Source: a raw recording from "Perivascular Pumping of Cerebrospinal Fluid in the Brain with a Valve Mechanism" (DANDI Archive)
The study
The authors imaged penetrating branches of the middle cerebral artery in living C57BL/6JRj mice by two-photon microscopy, at two depths (0 and 100 µm), with air puffs to the whiskers. They ask how arterial wall motion could pump cerebrospinal fluid along the spaces around these vessels.

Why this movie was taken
It is one of many recordings made to study the blood-flow response to neural activity; it was not chosen for what it shows and may be uneventful. It is recording 7 of female mouse 313, 87 days old, at 0 µm, the upper plane. FITC dye in the blood makes vessel lumens bright, so their width reports vessel diameter; the fluid and tissue around them are not labelled. There is one grayscale panel: the round profile near the centre is the penetrating artery in cross-section, with other vessels around it. Protocol timing: baseline 0 to 30 s, whisker air puffs 30 to 60 s, no stimulus 60 to 89 s. The 178 frames each average 57 raw frames (about 0.5 s; raw rate about 113 Hz), so heartbeat pulsation is not resolved. Contrast is fixed, gamma 0.8, enlarged 3x; no motion or bleaching correction. Scale is not recorded; the picture may be rotated or mirrored. Comb-like edges would be a scan artefact.

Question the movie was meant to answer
Does the diameter of the artery change during the recording, and if so, when and how?

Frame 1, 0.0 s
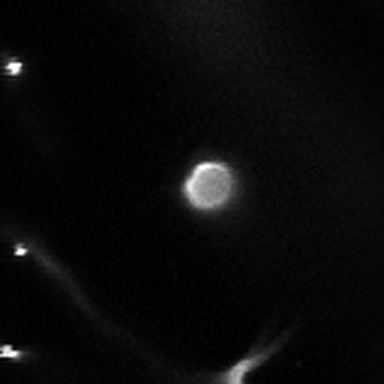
The penetrating artery carries blood from the middle cerebral artery's surface branches down into the cortex, and here we look along its axis at the upper plane, where it enters the brain. FITC fills the plasma, so the round bright profile is its lumen. The brighter rim around a dimmer core probably reflects a plasma-rich layer along the wall, with red cells, which exclude the dye, concentrated in the centre. The ring of smooth muscle that sets the diameter, the endothelium inside it and the fluid-filled perivascular space outside it are all unlabelled, so wall movement has to be read from the lumen edge.

In other work, active neurons, interneurons and astrocytes send vasodilator signals that lower smooth muscle calcium. The muscle then relaxes within seconds and blood pressure widens the artery. Slow spontaneous vasomotion, at around 0.1 Hz, also changes its width. The whisker puffs at 30 s will test the evoked response, and any widening should squeeze the surrounding fluid space.

At this baseline moment the artery is open and filled with blood, nearly round with a slight bulge on one flank, perhaps where it bends or a branch leaves. Fainter, branching vessels lie nearby. One frame cannot show how much tone the muscle holds; this is the reference width.

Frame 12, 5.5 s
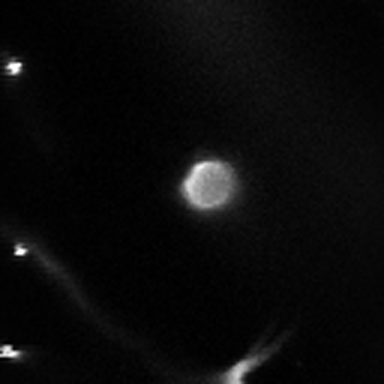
The artery is widening slightly on its own, well before the puffs. Its lumen edge has moved outward on most sides, adding about 4% to the width in a steady climb from the first frame. The neighbouring vessels hold their positions, so sideways drift of the tissue does not explain it, although a small focus shift along a slightly tapering vessel could contribute.

The smooth muscle ring is probably relaxing a little as its calcium falls, letting blood pressure push the wall out. With no stimulus, the likely drivers are vasomotion or a spontaneous change in arousal or whisking, and one rising phase cannot separate them. Two other recordings from this mouse also open with a small widening, so the start of imaging itself, by rousing the animal or while the focus settles, may be the trigger. The core and the bright plasma rim both become duller, perhaps because red cells are distributed differently as the lumen opens, though a settling focus would do the same. If the outer tissue boundary stays put, the wall is now taking space from the surrounding fluid. The first frame is therefore not a steady baseline.

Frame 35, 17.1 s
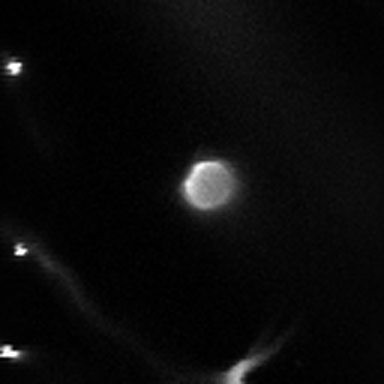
The artery swells a little further and then gives the gain back. From about 9 s its lumen widens by roughly 2 to 3%, stays there from about 12 to 16 s, and by 17.1 s is close to its 5.5 s width again. The smooth muscle is probably relaxing and re-tightening slightly against a steady blood pressure. A low wave lasting about 8 s is the size and pace expected of weak vasomotion, for which other work gives about 0.1 Hz [PMC12096159], but a single wave could equally be a brief change in arousal.

The outline becomes slightly more angular, with a flatter flank beside the bulge, and the plasma-bright rim is now strongest along that flank. Uneven red cell flow near a bend or branch could do this, as could a slight change in depth or tilt. The neighbouring vessels stay in place. With the wall back near its earlier position, the wave should leave little slow net displacement of perivascular fluid.

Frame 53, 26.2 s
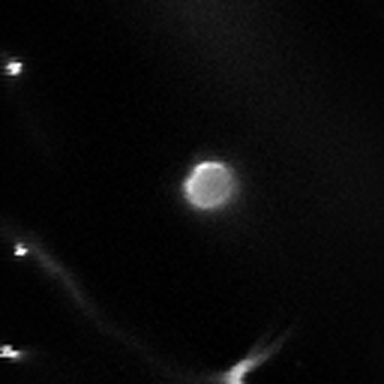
The artery narrows slowly and then levels off before the puffs. Its lumen loses about 3 to 4% between 17.1 and 26.2 s, mostly by 21 s, and comes back almost to the width of the first frame. The smooth muscle ring is probably regaining a little tension as the earlier swelling passes, and then holds a steadier balance against blood pressure. The early widening was therefore one slow, small swing rather than a lasting shift in tone, which fits weak vasomotion or a passing change in arousal.

Within the lumen, the plasma-bright rim becomes a little stronger on the side away from the bulge and weaker at the bulge itself. Red cells may be streaming slightly differently past the bend or branch, but the shift is small and a slight focus change could produce it, so it is not evidence of wall movement.

This lower plateau is the fairer reference for the whisker puffs starting at 30 s; the artery can evidently drift by about 4% around it without stimulation.

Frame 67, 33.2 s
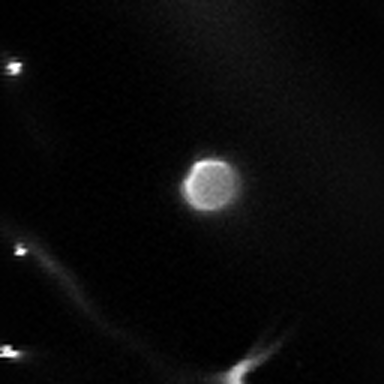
The artery starts to widen about 2 to 3 s after the whisker puffs begin. Its lumen holds the plateau width through 32.2 s, then by 33.2 s opposite edges have moved apart by roughly 5 to 8% by eye, more than the edge blur. Neighbouring vessels keep their positions, which argues against sideways drift, though a small focus shift could contribute.

This delay fits neurovascular coupling in other work, where active neurons and their partners lower smooth muscle calcium and the relaxing wall yields to blood pressure. The muscle is probably starting that relaxation here, but the early spontaneous widening means a single rise could still be coincidence or a change in arousal. It needs to persist or grow.

The plasma-bright rim becomes more continuous along the flattened flank and around the bulge, perhaps because flow past the bend or branch changes as the lumen opens. If the outer tissue boundary holds, the expanding wall should now be displacing some perivascular fluid, which remains unseen.

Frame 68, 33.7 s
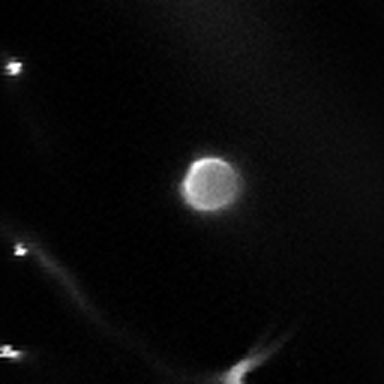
The artery keeps widening, so the rise that began about 3 s into the whisker puffs is continuing rather than flickering back. In half a second the lumen gains roughly another 3 to 5% in width by eye. That supports an evoked relaxation, with smooth muscle probably still losing calcium-driven tension and blood pressure pushing the wall out, though a chance arousal event remains possible.

The expansion is uneven. The wall moves out mainly at the flattened flank and on the side away from the bulge, while the bulge and the edge next to it stay almost still. The outline becomes rounder, as if the slacker wall were being inflated toward a circle. The bulge may be held by a branch or by closer contact with tissue, but a small tilt or focus change could also look lopsided; neighbouring vessels stay in place.

If the outer boundary is fixed, perivascular fluid would be displaced mostly on the moving sides.

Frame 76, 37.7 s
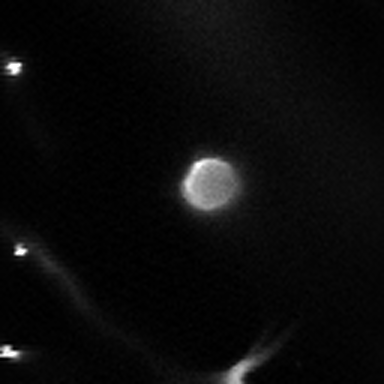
The artery reaches its peak width and then begins to constrict while the whisker puffs are still running. Its lumen gains another 2% or so to a peak at about 34.7 s, roughly 15% wider than just before the response, then narrows steadily from about 35.5 s. By 37.7 s it has lost about 5% from that peak. The wall draws in on most sides and the flank beside the bulge flattens again, undoing part of the earlier rounding. Neighbouring vessels stay in place, though a small focus shift remains possible.

The smooth muscle has probably stopped relaxing and is regaining some calcium-driven tension. In other work in awake mice, 30 s of whisker puffs dilated penetrating arterioles within 5 s and the dilation then grew further while the puffs lasted [PMC9780254]. The early rise here fits that, but the early reversal does not. Adapting neural responses, growing vasoconstrictor or myogenic feedback, or a brief arousal response at puff onset could each cut the dilation short. If the outer boundary is fixed, the displaced perivascular fluid would now start to return.

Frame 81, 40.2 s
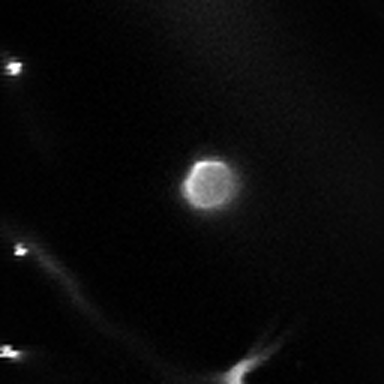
The artery keeps constricting although the whisker puffs continue. Its lumen loses about another 4% in width at an even pace and has now given back roughly two thirds of the dilation. The rise took about 2 s and the fall has already lasted 5 s, so the smooth muscle probably regains tension much more slowly than it lost it. A transient response to puff onset, adaptation or a passing arousal event could each explain this, so a sustained dilated plateau now looks less likely.

The constriction is uneven. The wall draws in most just beyond the flattened flank and opposite the bulge, and a second flat facet with a sharp plasma-bright rim appears there, while the bulge barely moves. Stronger local muscle contraction or uneven tethering could make these facets, though a slight focus change could contribute, and the facet is so shallow that coarse sampling may exaggerate it. Neighbouring vessels stay in place.

If the outer boundary is fixed, the perivascular space should be refilling, mainly beside the retreating wall.

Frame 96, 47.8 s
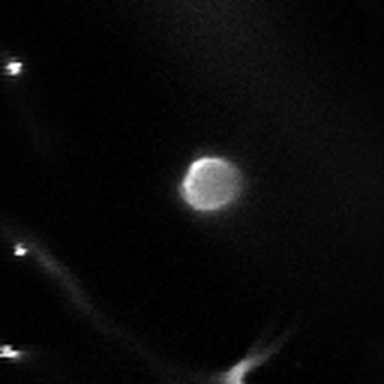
The artery finishes constricting and then dilates a second time while the whisker puffs are still running. Its lumen goes on narrowing by another 3 to 4% until about 43 s, back to its pre-puff width, and rests there until 46.3 s. It then gains about 10% by 47.8 s, so smooth muscle tone probably drops quickly and blood pressure pushes the slacker wall out.

Simple adaptation to the puffs, offered earlier for the constriction, does not predict this rebound. The two rises start about 14 s apart, which could mean slow vasomotion emerging during stimulation, separate responses to groups of puffs, or repeated bouts of arousal or whisking; two cycles cannot separate these. The sharp rise from a resting stretch looks less like a smooth oscillation.

The wall again moves most on the side away from the bulge and rounds out the flat facets, while the bulge shifts little. That repetition favours uneven tethering, though brain movement could repeat a focus shift even with neighbouring vessels staying in place. If the outer boundary holds, perivascular fluid is being displaced again, mainly on the mobile sides.

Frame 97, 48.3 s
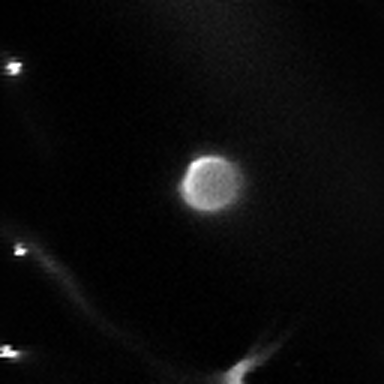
The artery is still dilating, so the second rise continues while the puffs run. Its lumen gains about another 2 to 4% in width in half a second, much like the steps just before it, so nothing yet shows the rise slowing. The smooth muscle is probably still losing tension, with blood pressure pushing out the slackening wall.

The wall advances mainly beyond the flattened flank, while the bulge barely moves. The flank itself becomes straighter, with a more continuous plasma-bright rim, even as the lumen widens. This weakens the idea that facets mark local contraction; a tethered or stiffer stretch of wall, or a slight focus change, fits better. The neighbouring vessels stay in place.

If the outer boundary holds, more perivascular fluid is being displaced, mostly beside the advancing wall. The trigger is no clearer: vasomotion, arousal and the puffs all remain possible.

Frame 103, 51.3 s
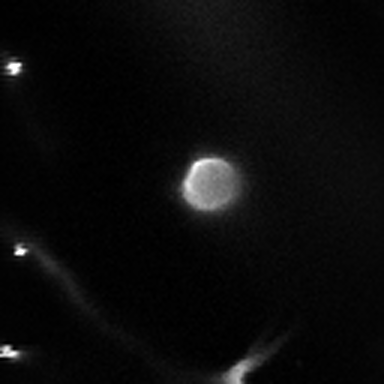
The artery's second dilation peaks and turns into constriction, with the whisker puffs still running. Its lumen stays at its widest, about 17% above the pre-puff width, from 48.3 to 49.3 s, then narrows steadily, ending about 4 to 5% below that peak at 51.3 s. The smooth muscle is probably regaining tension and squeezing against blood pressure.

Both dilations under the puffs now share a shape: a fast rise over about 2 s, a short peak, then a slower fall, with peaks about 14 s apart. That spacing would fit slow vasomotion near 0.07 Hz, but the lopsided shape and the resting stretch between them look more like separate bursts, perhaps of arousal, whisking or puff-driven activity. Two cycles cannot decide.

The wall draws in mainly beyond the flattened flank and opposite the bulge, while the bulge moves less, again favouring uneven tethering. A focus shift remains possible, though neighbouring vessels stay in place. If the outer boundary holds, perivascular fluid is probably returning beside the retreating wall.

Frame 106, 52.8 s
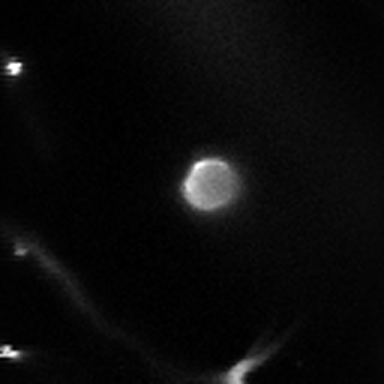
The artery goes on constricting while the puffs continue. Its lumen loses another 2 to 3% from 51.3 to 52.8 s, somewhat more slowly than before, so smooth muscle tension is probably still rising against blood pressure but approaching balance. The lumen remains well wider than before the puffs.

The outline becomes more polygonal. The shoulder beyond the flattened flank draws in slightly and the stretch between them flattens, with a sharper plasma-bright rim, while the bulge stays put. A similar facet appeared at 40.2 s, also after narrowing, so the wall may flatten along the same tethered or stiffer stretches whenever pressure stretches it less.

A small, very bright spot beside the faint neighbouring vessel dims abruptly after 51.8 s and is still dim at 52.8 s. It may be a thin vessel segment leaving focus, or a capillary whose dyed plasma is displaced by passing blood cells. The other bright spots hold steady, so a uniform focus shift is not obvious. Any perivascular fluid movement would now be slow.

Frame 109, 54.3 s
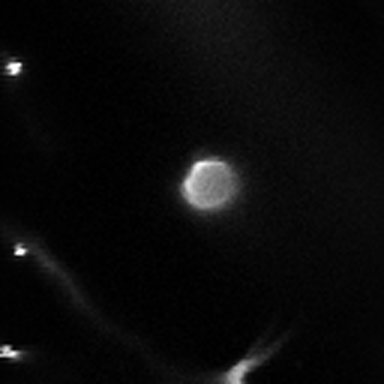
The artery is still constricting at much the same slow pace: its lumen loses about another 2% by 54.3 s, on every axis. The smooth muscle is probably adding a little tension while the puffs continue, so this second dilation is fading before the stimulus ends, as the first did. It is not yet fully undone, since the lumen is still about 6% wider than before the puffs.

The facet beyond the flattened flank straightens further under a sharp plasma-rich rim, and the wall indents slightly where the flank meets the bulge. This again fits a wall that flattens along the same stiffer or tethered stretches as it narrows.

The small spot beside the faint vessel regains full brightness by 53.3 s, in the same place, after a dip of about a second. Probably it is a capillary seen nearly end-on, whose dye-filled plasma was displaced by passing blood cells. A brief local depth change remains possible, but the facet outlasts the dip, so the two probably have separate causes.

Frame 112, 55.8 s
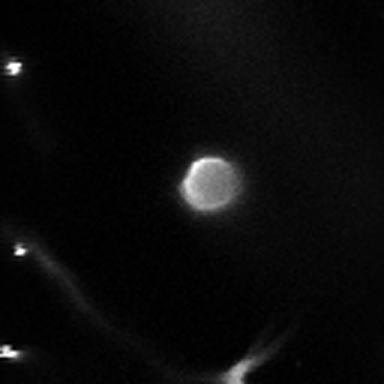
The artery reverses and starts a third dilation, still under the whisker puffs. Its lumen narrows slightly until about 54.8 s, then gains about 7% by 55.8 s, at least as fast in the second half second as in the first. Smooth muscle tension is probably dropping again, with blood pressure pushing the wall out. The rise begins before the previous constriction is complete, from a lumen about 5 to 6% wider than before the puffs, so a fresh dilator signal seems to interrupt the recovery.

This rise begins only about 8 to 9 s after the second, whereas the first two were about 14 s apart. The uneven spacing weakens a regular 0.07 Hz vasomotion and fits irregular bursts of arousal or whisking better, although vasomotion can itself be irregular and repeated puffs may contribute.

The wall moves most beyond the flattened flank and opposite the bulge, and the facet bows outward, supporting a wall that flattens when narrowed and is smoothed as it stretches. The neighbouring vessels stay in place, though a focus shift remains possible. If the outer boundary holds, perivascular fluid is again being displaced.

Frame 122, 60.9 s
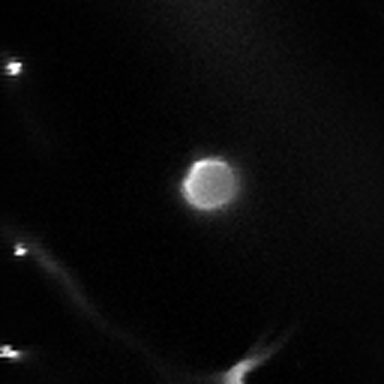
The artery's third dilation peaks and reverses before the puffs end, so the end of stimulation did not start this constriction. Its lumen widens about 3% more to a peak at 56.8 to 57.3 s, about 16% above the pre-puff width, then loses about 6%, mostly by 59.4 s, and keeps narrowing slowly through 60.9 s. The smooth muscle is probably regaining tension at the same slow pace as after the other two dilations, with the lumen still 8 to 9% wider than before the puffs.

The peak comes only about 8 s after the second, so the spacing remains irregular. Repeated arousal or whisking bouts, irregular vasomotion and fluctuating puff responses all remain possible, but a single sustained response to stimulation does not fit.

The wall retreats most opposite the bulge and at the facet beyond the flank, which straightens again, as uneven tethering would predict. Neighbouring vessels stay in place, though a focus shift remains possible. If the outer boundary holds, perivascular fluid has probably begun to return on the mobile side.

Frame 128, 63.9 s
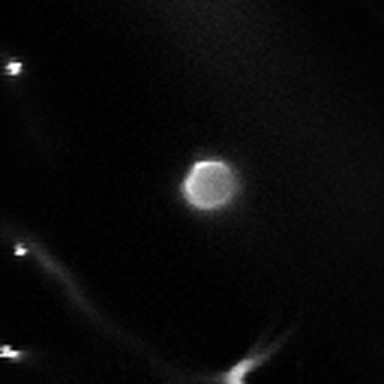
The artery keeps narrowing slowly after the puffs end. Its lumen loses roughly 5% between the facet beyond the flattened flank and the opposite wall from 60.9 to 63.9 s, and about 3% across the other axis. The smooth muscle is probably still gaining a little tension. This is slower than the drop that ended the third dilation, and fits a tail of that constriction. Loss of puff-driven dilator signals may add to it, but the constriction began before 60 s, so timing cannot separate the two. The lumen is still about 4 to 5% wider than before the puffs, so recovery is not complete.

The facet does much of the moving: it retreats and straightens under a sharp plasma-rich rim, while the bulge barely shifts. The neighbouring vessels stay in place, though a slight focus change could contribute. If the outer boundary holds, a little perivascular fluid is probably returning beside the facet.

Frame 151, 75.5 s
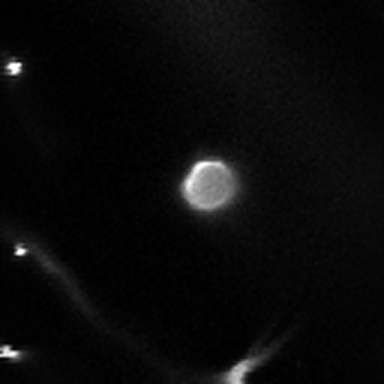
The artery finishes its constriction and then widens again, weakly and slowly. Its lumen narrows another 3% to almost its pre-puff width by about 66 s, then gains about 5% over the next 7 s, peaking near 73 s, and has eased back only slightly by 75.5 s. The wall moves outward on nearly every side, so this is a small dilation, probably from a slight fall in smooth muscle tension, although at this size a focus change could contribute.

This swing differs from the dilations under the puffs: it is about a third as large and takes about 7 s to rise instead of 2 s. It is only a little larger than the swing during the baseline, so weak vasomotion or a mild change in arousal explains it better than a delayed response to whisker stimulation. The large, fast dilations have so far occurred only during the puffs, which favours a link to them, directly or through puff-triggered whisking and arousal, although one stimulus period cannot exclude coincidence.

The facet persists, and the plasma-rich rim becomes more continuous toward the bulge, probably through altered red cell flow or slight focus change. Slow wall motion should now be moving a little perivascular fluid, much less than during the large dilations.

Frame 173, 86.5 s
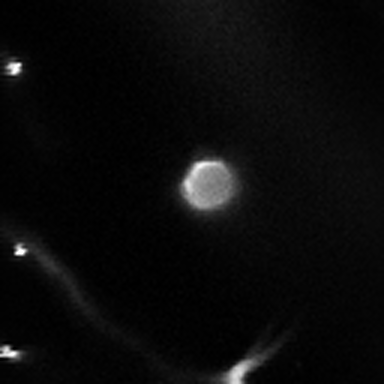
The artery narrows and widens once more, in a second small swing after the puffs. Its lumen loses about 3% from 75.5 to 80 s, regains 4 to 5% by 82.5 s, and then eases by about 2 to 3% to end close to its 75.5 s width. The wall moves outward on all sides in that rise, so smooth muscle tension is probably falling and recovering slightly, though a small focus change could add to it.

This peak comes about 10 s after the one near 73 s. Two small swings at that spacing fit vasomotion near 0.1 Hz, as reported in other work [PMC12096159], but two cycles are few and mild arousal changes could look alike. The swings stay far smaller than the three dilations under the puffs, so those still stand out as linked to the stimulus, whether through neural signals or puff-triggered whisking and arousal; coincidence is still not excluded.

The outline becomes slightly more hexagonal, with a notch between flank and bulge, although the net width barely changes. Small changes in flattening, tilt or focus could do this, so shape alone is a poor guide to tone.

The slow swings are probably moving a little perivascular fluid to and fro; heartbeat-driven wall motion cannot be judged here.

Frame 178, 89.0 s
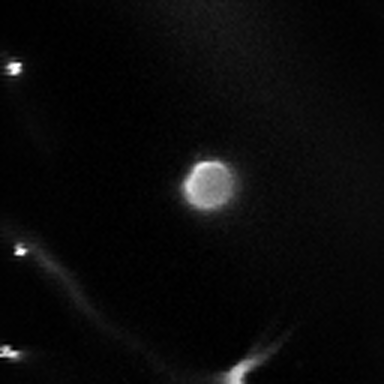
The artery ends the recording narrowing gently, 29 s after the last puff. Its lumen loses about 2 to 3% from 86.5 to 89.0 s, completing the second small swing, and finishes within about 2% of its width just before the puffs. The smooth muscle has probably returned to its resting tone, around which it still drifts a little. The facet's outer corner rounds off slightly, a change too small to tell wall shape from tilt or focus.

Over the whole recording, the diameter does change: a slow swing of about 4% before the puffs, three irregularly spaced dilations of about 15 to 17% during them, each reversing before they ended, and two weak swings of about 5% afterwards. The large dilations rise in about 2 s and fade over 8 s or more, and their timing favours responses to the puffs, through neural signals or triggered whisking and arousal. One trial without behavioural recording cannot separate these from irregular vasomotion, but the small swings before and after show what the artery does when left alone. The movie shows wall movement only; perivascular fluid flow remains inferred.

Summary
The penetrating artery carries blood into the cortex. Its smooth muscle sets its width against blood pressure, and the FITC-filled lumen reports that width. Before the puffs the artery made one slow swing of about 4%, widest near 12 to 16 s, and settled by about 21 s. During the puffs it dilated three times: from about 32.5 s (peak 34.7 s), from about 46.5 s (peak 48.3 to 49.3 s) and from about 55 s (peak near 57 s). Each dilation rose in about 2 s, faded more slowly, and reversed while the puffs continued. The last fade ended at about 66 s. Two weaker, slower swings of about 5% followed, with peaks near 73 and 82.5 s.

Smooth muscle probably lost and regained calcium-driven tension each time, and ended close to its resting tone. If the outer boundary held, each dilation would have displaced perivascular fluid, but the movie cannot show that, and in other work the soft brain tissue yields around dilating arterioles [PMC7441569].

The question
Yes, the artery's diameter changes, and the movie shows this clearly. Against the settled width just before the puffs, the three dilations reach about 15, 17 and 16%. Against the narrower first frame, the lumen is about 15% wider at 33.7 s, 19% at 48.3 s, 11% at 60.9 s and 4% at 89.0 s. The first rise begins 2 to 3 s after puff onset. Changes without stimulation are 4 to 5%.

The cause is answered only partly. Timing favours the puffs. Two other recordings of this mouse, one at this depth and one deeper, also show repeated dilations of about 10 to 19% starting around puff onset, roughly 8 to 10 s apart, the last beginning about 1 s after the nominal end. A second mouse dilated once soon after puff onset, and a third showed no clear response. Without behavioural recording, arousal, whisking or irregular vasomotion cannot be excluded. One neighbouring vessel dims by roughly 10% at each peak, so a small focus shift may alter the size estimates.

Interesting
1. The artery dilates repeatedly, at uneven intervals, under one puff period, instead of holding or building its width as awake arterioles did in other work with 30 s of puffs [PMC9780254]. Grouped puffs, bouts of whisking or arousal, or stimulus-provoked vasomotion could cause this. I am confident of the repeats, not the cause. Test: many trials with logged puff times, whisker and pupil video, plus smooth muscle calcium imaging.

2. The wall moves unevenly: at each peak the bulge travels only about a quarter to two fifths as far as the side opposite it and the stretch beyond the flat flank. Tethering to a branch or tissue, or uneven muscle, could push perivascular fluid mainly to one side. Confidence is moderate, because tilt could mimic it and the far edge is blurred. Test: fast volume imaging with labelled wall and perivascular fluid.

3. The plasma-bright rim stays strongest on the bulge, the flank and the stretch just beyond it at every width. Red cells may stream off-centre past a bend or branch, or the lumen may slant through the focal plane there. Confidence is low. Test: depth stacks and labelled red cells, checking whether the rim follows vessel shape or flow.

